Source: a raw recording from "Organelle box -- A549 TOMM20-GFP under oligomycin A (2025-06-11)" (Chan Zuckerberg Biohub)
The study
Live, uninfected A549 human lung adenocarcinoma cells, GFP-tagged at endogenous TOMM20 (mitochondrial outer membrane), received oligomycin A (0.5 or 5 µM), which blocks mitochondrial ATP synthase, or DMSO vehicle, 3 h or 21 h before the first frame. Each of the six conditions has one well with nine fields; fields of one well may overlap and are not independent replicates.

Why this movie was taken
It is one field of a collection imaging an organelle marker under a drug, not chosen for what it shows. These cells got 0.5 µM oligomycin A 21 h before the first frame. Top left: TOMM20-GFP. Top right: brightfield, one plane. Bottom left: nuclear stain. Bottom right: merge, GFP green, nuclei magenta. Spinning-disk confocal, 0.349 µm per pixel. Only 3 frames, at 21, 22 and 23 h after treatment, so cells can move, divide or detach unseen between them. GFP is a maximum projection that may not span the whole cell depth. Fluorescence is reduced in size and shown at gamma 0.7 with fixed contrast; the brightest parts can saturate. Bleaching, drift and focus are uncorrected. There is no frame from before treatment.

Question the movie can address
What do the mitochondria, nuclei and cell outlines look like at this dose and time, and do they change between frames?

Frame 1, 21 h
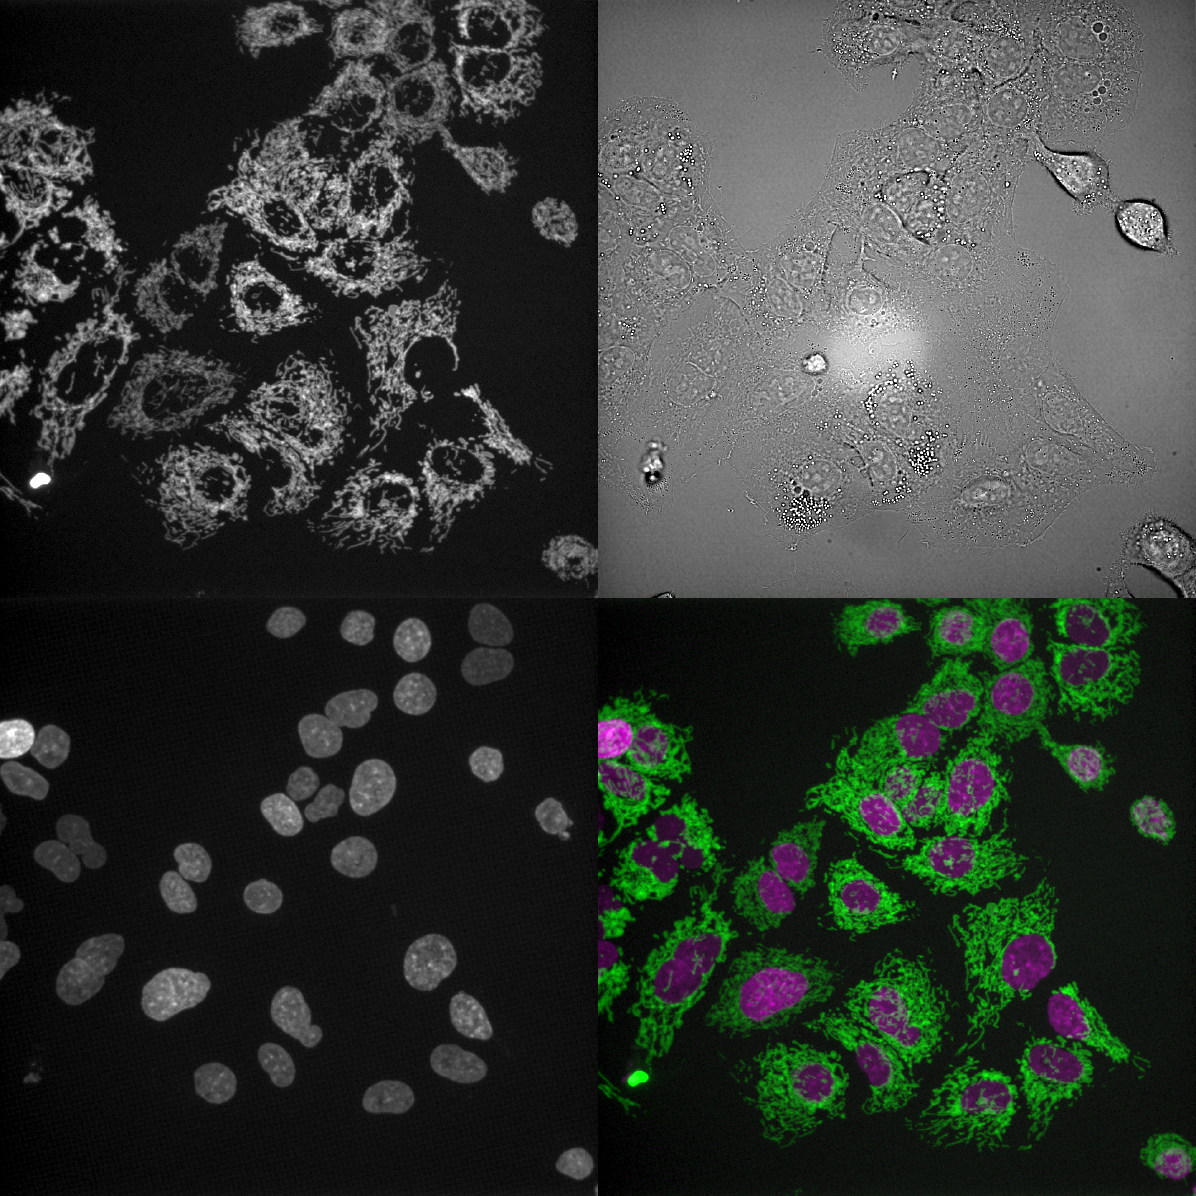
A549 cells normally make ATP both by glycolysis and by mitochondrial respiration, in which protons flowing back through ATP synthase drive ATP production. Oligomycin A blocks that proton path: in A549 it stops about 88% of basal respiration (PMC10179244), the inner-membrane potential usually rises, and in many cultured cells glycolysis makes up much of the lost ATP. TOMM20, an import receptor on the outer membrane, shows where mitochondria are and how they are shaped, but not their potential or ATP output.

After 21 h at 0.5 µM, most cells are still attached and spread, and they keep extensive mitochondria: tubules and shorter pieces crowd around the nucleus and reach toward the periphery, so the population has not collapsed into uniform fragments. TOMM20 level varies between neighbours. Most nuclei are smooth and uncondensed, with no clear mitotic figure. Several are lobed; at the left an oval nucleus lies beside a three-lobed one, each with its own mass of mitochondria, so they probably belong to two neighbouring cells. Some cells are packed with refractile droplets, possibly lipid. Two compact cells at the upper right are poorly spread, and the outer one has an irregular nucleus with small DNA-containing bodies beside it, perhaps micronuclei or nuclear blebs. A small, intensely TOMM20-positive body is probably a dead-cell remnant. A vehicle field of the same age also holds tubular mitochondria, lobed nuclei and droplet-bearing cells, so none of these features by itself marks an oligomycin effect.

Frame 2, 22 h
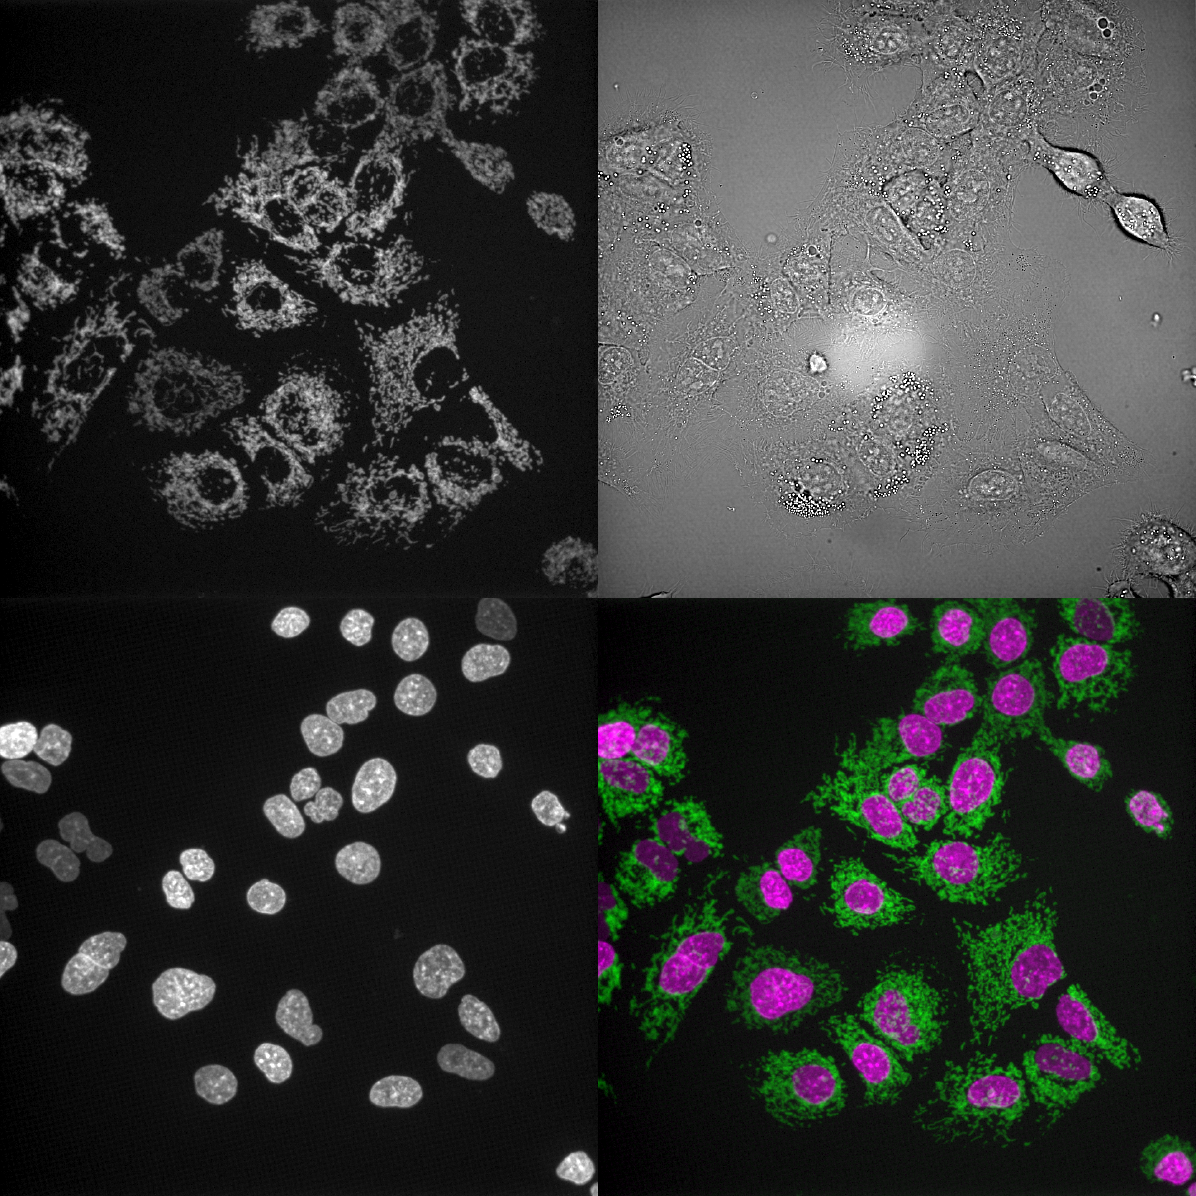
Mitochondria shorten modestly over this hour: the share of the TOMM20 network in connected pieces longer than 10 µm falls from about 61 to 52%, and the large cell at the lower right and its neighbours keep a broad network with fewer long tubules. Dimming or mild blur alone would not break up the network this much. Fission outpacing fusion could do it, but a vehicle field of the same age shortens by a similar amount, so oligomycin need not be the cause. OPA1 cleavage under oligomycin is also conditional: in RPE1 cells it occurred when they relied on respiration, not on glycolysis (PMC4021475). TOMM20 signal drops by about a quarter, which bleaching could explain and need not mean lost mitochondria.

Most nuclei take up more dye: their total stain roughly doubles while their area falls only about 4%, so uptake rather than chromatin condensation explains the brightening. A few stay dim, suggesting that uptake or retention differs between cells. Two neighbouring nuclei left of centre have shrunk slightly more than most while nearly tripling in stain.

Nobody has visibly divided, and cells stay nearly in place, but fine fibres now fringe several free cell margins, especially in the groups at the upper left and top, as if the edges had begun to pull back. The outer poorly spread cell has lengthened and stays attached. The bright remnant has gone, probably detached.

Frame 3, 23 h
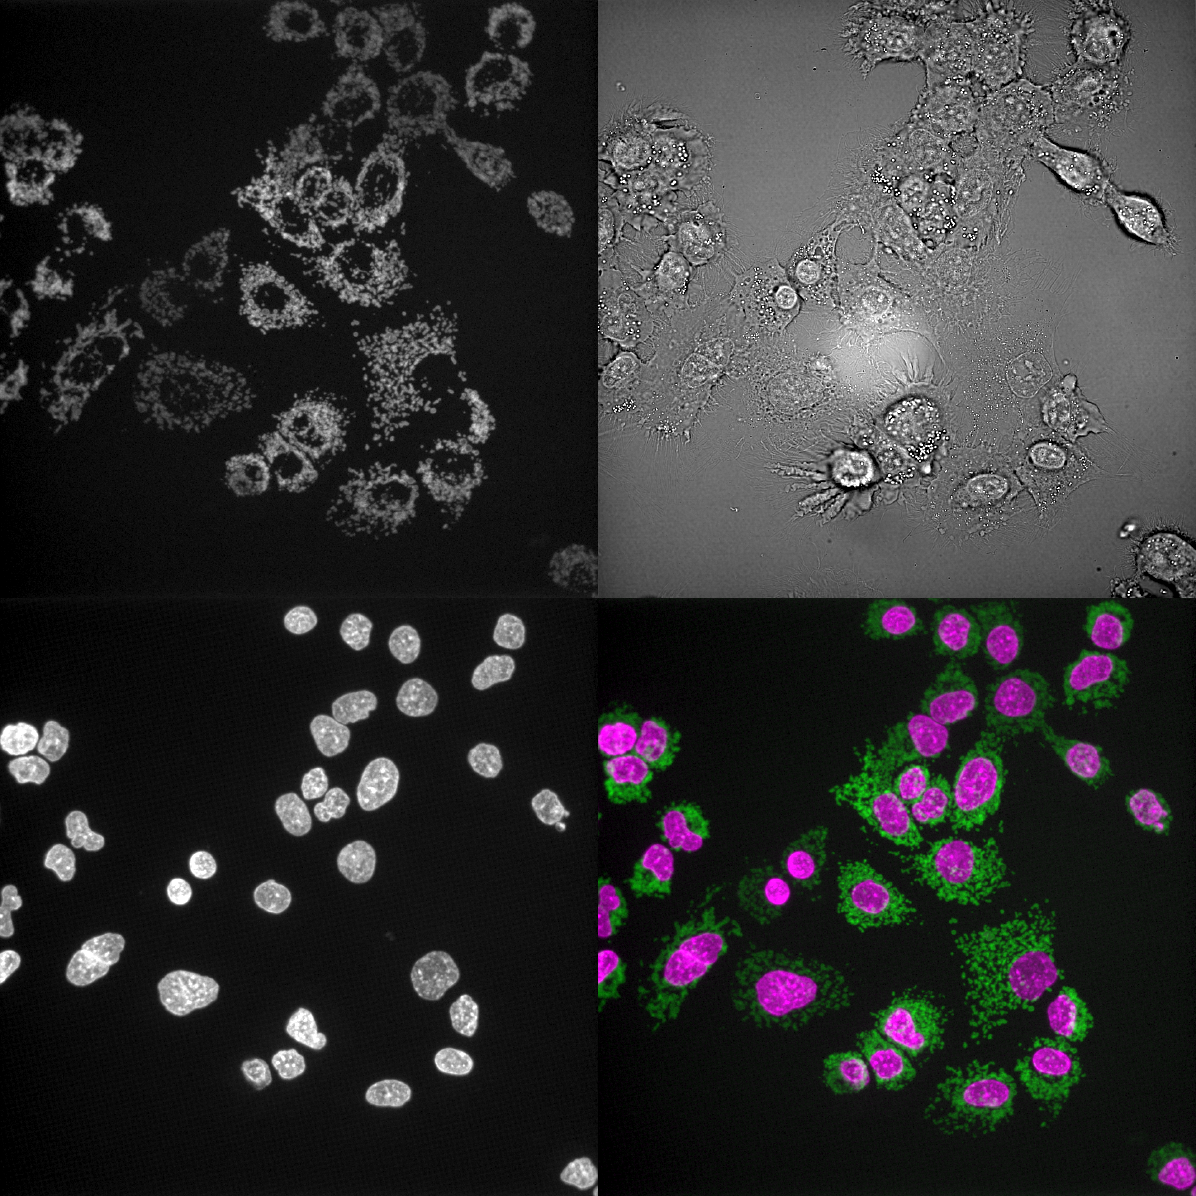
The mitochondrial network has now broken up across most of the field. The large cell at the lower right and its neighbours hold separate, rounded TOMM20-positive grains where short tubules lay an hour ago. The grains are individually resolved, and neither blur nor dimming would produce so large a loss of long pieces, so the fragmentation is real. Fission outpacing fusion is the probable cause; a few grains look ring-shaped, as swollen mitochondria can, but no general widening is detectable.

Many cells are also pulling in their edges. One droplet-laden cell at the bottom has rounded up, leaving thick retraction fibres still attached, which suggests a contracting cortex or weakened adhesion.

Most nuclei shrink by about a fifth while their total stain no longer rises, so compaction now accounts for the brightening of already stained nuclei; the formerly dim ones still gain dye. Two neighbouring cells left of centre are probably dying: their nuclei have become the smallest, roundest and most intensely stained, yet their cytoplasm remains spread, unlike classic apoptosis. Their TOMM20 has dimmed only in line with the rest of the field.

Oligomycin is not required for this pattern. Vehicle fields imaged the same way fragment about as much, and two fields given vehicle for only a few hours also retract, round up and shrink their nuclei, whereas another field of this oligomycin well and a vehicle field of the same age change less. A factor that varies between fields, such as light exposure with the DNA dye, is a likelier main cause; illumination is known to turn mitochondria into round, hollow bodies (PMC8161535). The drug may still add to it.

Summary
A549 cells can draw ATP from glycolysis and from respiration. Oligomycin A blocks ATP synthase, so cells must lean on glycolysis. At 21 h most cells were spread, with smooth interphase nuclei and TOMM20-labelled tubules around the nucleus and toward the edge. By 22 h mitochondria were modestly shorter, most nuclei held about twice the stain at nearly unchanged size, and fine fibres fringed some cell margins. By 23 h the network was mostly separate grains, probably because fission outpaced fusion. The large cell at the lower right fragmented its mitochondria while still spread, so rounding up is not needed for this change. Other cells pulled in: one at the bottom left retraction fibres behind, and the upper-right pair of spread cells shrank. Nuclei lost about a fifth of their area, and two neighbours left of centre, probably dying, had the smallest, most intensely stained ones. No division was seen. TOMM20 signal roughly halved, which bleaching could explain, and TOMM20 cannot report ATP or membrane potential. Vehicle fields show the same kinds of change, so this sequence is not evidence of an oligomycin effect.

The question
The movie answers the descriptive question clearly. Mitochondria go from tubular (21 h) to shorter (22 h) to mostly granular (23 h): the share of the network in connected pieces longer than 10 µm falls from about 61 to 52 to 44%. Nuclei gain dye from 21 to 22 h, then compact by 23 h. Edges begin to pull back at 22 h, and many cells retract by 23 h, while others stay spread. The cause is not the drug alone. A vehicle field of the same age and two vehicle fields treated for only 3 h lose long mitochondrial pieces by about the same proportion, roughly a fifth to a quarter. Both 3 h vehicle fields also retract and shrink nuclei, though the 21 h vehicle field and another field of this oligomycin well keep their outlines better. Differences between fields are thus as large as those between treatments. Light damage, perhaps sensitised by the DNA dye, is a plausible shared cause; an added contribution from oligomycin cannot be excluded with one to two fields per condition.

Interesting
Nuclei in neighbouring cells gain dye at different times: one of the upper-right pair of spread cells brightens by 22 h, the other by 23 h. If the stain is a Hoechst-type dye, export could differ: A549 cultures contain a minority of Hoechst-dim, ABCG2-rich cells (PMC6000669). Nuclei in vehicle fields brighten unevenly too, so energy failure under oligomycin is not needed; slow uptake or membrane damage could also explain it. Low confidence; test with an ABCG2 inhibitor and a membrane-integrity dye.

The two adjacent cells left of centre condense their nuclei together, slightly by 22 h and strongly by 23 h, and share low TOMM20 from the start. They may be sisters inheriting similar vulnerability, but a nearby low-TOMM20 cell does not condense its nucleus to that degree. Synchrony is clear at hourly sampling, kinship a guess; test with lineage tracking, a caspase reporter and a membrane-integrity dye.

The elongated cell at the left still has some short tubules at 23 h while many cells are granular. It loses long pieces about as much as the field does, and crowding of its mitochondria could make them look joined, so a difference in fusion capacity is only a guess. Low confidence; test with frequent low-light imaging, and image an unilluminated vehicle field only at 23 h to see how much of the change comes from imaging itself.

